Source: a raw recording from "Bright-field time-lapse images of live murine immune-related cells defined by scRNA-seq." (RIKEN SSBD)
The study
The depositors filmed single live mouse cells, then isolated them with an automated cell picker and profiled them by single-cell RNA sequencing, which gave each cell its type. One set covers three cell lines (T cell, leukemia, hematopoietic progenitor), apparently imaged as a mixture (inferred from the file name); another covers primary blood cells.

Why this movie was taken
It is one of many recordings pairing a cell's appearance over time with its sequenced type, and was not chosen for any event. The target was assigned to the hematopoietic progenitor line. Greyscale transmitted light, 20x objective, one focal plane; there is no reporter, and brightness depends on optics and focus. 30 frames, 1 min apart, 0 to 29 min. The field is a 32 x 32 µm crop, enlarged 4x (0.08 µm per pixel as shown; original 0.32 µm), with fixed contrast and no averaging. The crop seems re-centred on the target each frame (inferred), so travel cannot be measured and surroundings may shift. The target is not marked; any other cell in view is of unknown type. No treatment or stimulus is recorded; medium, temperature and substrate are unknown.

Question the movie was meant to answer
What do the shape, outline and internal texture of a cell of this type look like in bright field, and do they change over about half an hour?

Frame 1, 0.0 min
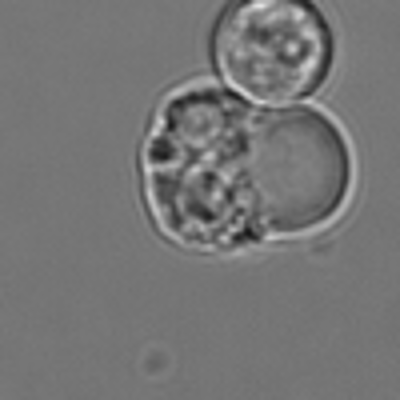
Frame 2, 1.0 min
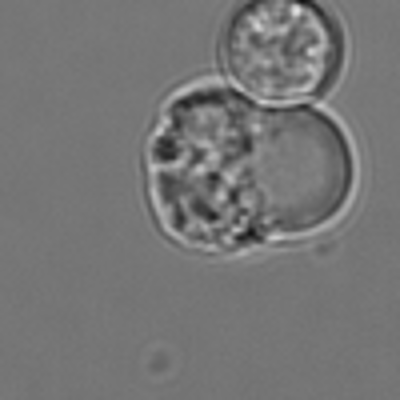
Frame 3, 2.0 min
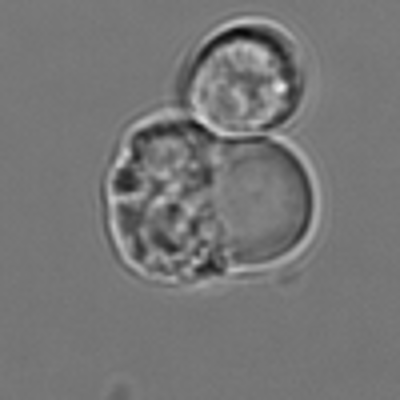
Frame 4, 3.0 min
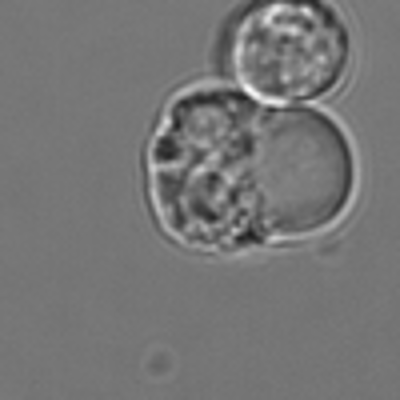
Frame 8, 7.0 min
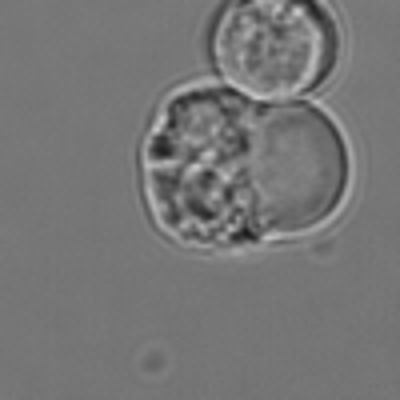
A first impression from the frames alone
A cell-sized, organelle-free lobe persists for half an hour with no membrane line visible between it and the packed organelles. Seen: the smooth lobe, about 10 µm wide, neither retracts, ruptures nor fills with granules in 30 frames. The organelle mass ends at a nearly straight front that stays in place. That front lacks the sharp dark and bright edge seen around the lobe's free side. Known: healthy blebs usually retract within one to two minutes, and small organelles in a fluid should slowly mix into an open space. Inference: the organelles may be held in a set gel or collapsed cytoskeleton next to a fluid bleb. The missing inner edge slightly favours this over a vacuole with its own membrane, although a tilted membrane could be invisible in one focal plane. The lasting separation of fluid and solid parts is the least explained feature of this cell.

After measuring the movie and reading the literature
Probably dying cell: clear bubble beside frozen granules
In one film of mouse blood-line cells, a cell carried a clear bubble about as wide as a whole cell for half an hour beside granules that hardly moved, while faint material inside the bubble changed every minute; the cell was most likely dead or dying, although no viability dye was used.

What is missing comes first. No dye, z-stack or cytosolic marker exists for this movie, so death, a dividing membrane, and continuity between lobe and body are all untested. Everything below concerns one cell.

The observation holds. A smooth lobe about 9.5 µm wide stays beside a granular body for 30 frames, and no granule enters it. The boundary drifts only about 0.6 µm, towards the lobe, in the last ten minutes. It is not perfectly still: the lobe flattens and its top moves out by 0.5 µm, and the body turns about 5 degrees.

The strongest result is motion. In 29 of 29 one-minute pairs the body is almost unchanged (correlation 0.93-0.99, local movement about 0.03 µm). The neighbour touching it has a median correlation of 0.74, and cells in five other movies 0.42-0.59. None of 75 pairs from those movies reaches the body's lowest correlation. Two of 17 neighbour pairs do, though none moves as little. Live cells roll, which widens the gap.

The lobe behaves differently. Its faint texture correlates only 0.28 after a minute. Body texture dimmed to the same strength with real noise would still give 0.85, so something in the lobe's light path is changing. The half away from the neighbour shows it too, but light from the moving neighbour may contribute. This leans towards held granules beside fluid, as the first reader guessed; it does not tell a bleb from a vacuole.

The outline of lobe and body loses about 40% of its contrast while debris focus and body texture stay the same. Dilution or leakage would do that; so might a change in height.

The missing membrane line carries little weight. An inner membrane between similar fluids, or tilted, would be faint, and a weak band does appear along the front late.

The simplest account is a dead or dying cell: arrested, set cytoplasm and a bubble that no working cortex pulls back (inference, about 75%). PMC5682879 already describes cells that stop moving and grow rounded extrusions; PMC6294780 shows balloons; PMC10611922 retained organelles. What remains new is one undated, undyed cell in which both compartments are measured together.

Could processing produce this? Motion was measured on single frames, not averages. The fourfold enlargement smooths texture equally in every movie. The crop is registered out. A 30-minute excerpt cannot show onset or end, and one-minute sampling cannot show fast jitter. Averaged frames were used for the rim and front comparisons.

It recurs in none of five other movies. The target is unmarked, so the sequenced type may belong to the active neighbour (inference).

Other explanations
1. Giant vacuole with its own membrane: about 12%. For: smooth round compartment; weak band along the front late; changing contents fit a vacuole as well as a bleb. Against: the lobe's free side makes the outer contour with a strong rim. If the cell is living, the frozen body is unexplained. The missing inner line is not evidence: a membrane between similar fluids, tilted or under granules, would be faint.

2. Two touching objects (a ghost cell and a granular cell): about 10%. For: lobe size near that of a cell; dark material and a second line at the lower junction; the fitted circle runs under the granules. Against: outer contour looks continuous. One focal plane cannot settle it.

3. Living cell with a stable bleb: about 2%. For: slow reshaping. Against: the frozen body in 29/29 pairs.

4. Focus, crop, averaging or repeated-frame artefact: about 1%. Neighbour changes between frames; crop jumps of up to 36 px are registered out.

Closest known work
NEAREST: PMC5682879 (opened): macrophages in pyroptosis stop moving when the membrane becomes permeable, then show enlarging rounded membrane extrusions; death and lysis are separable. Same: stopped motion with a rounded extrusion. Differs: known trigger, dyes, macrophages. Left as new: only the side-by-side measurement in one cell of a frozen granular body and a lobe whose faint content changes.

PMC6294780 (opened): balloon-like protrusions at loss of membrane integrity, with swelling first. Same: balloon shape. Differs: onset and trigger known.

PMC10611922 (opened): organelles stay inside pyroptotic corpses while soluble proteins leave. Same: organelles held; soluble loss is only inferred here. Differs: biochemistry and dyes; lobe geometry not found in the passages read.

PMC6414319 (opened): apoptotic blebs retract slowly; mitochondria stay out of dynamic blebs. Same: slow or absent retraction, organelle exclusion. Differs: human stem cells.

PMC11542918 (opened): giant single vacuole after actin loss in suspended cells; nearest to the vacuole rival. Differs: drug-induced over hours, pro-survival.

PMC7817837 (abstract only): cytoplasm more disordered in expanding than retracting blebs. Differs: minute-scale live blebbing.

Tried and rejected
Fitted-circle diameter as swelling (9.5 to 11.4 µm): rejected; direct rim positions show reshaping, side in and top out.
Left-edge and bottom-edge tracking: rejected; it jumps between two lines.
Row-by-row front contrast as a membrane test: rejected; granules dominate it.
Body decorrelation from frame 1 as granule mixing: rejected; a 5-degree turn explains part of it.
Integer-pixel displacement of 0.00 µm: replaced by the sub-pixel 0.026 µm.
Noise as the cause of the changing lobe texture: rejected by the dimmed-body control.
Neighbour light as its sole cause: disfavoured by the lower half of the lobe but not excluded.

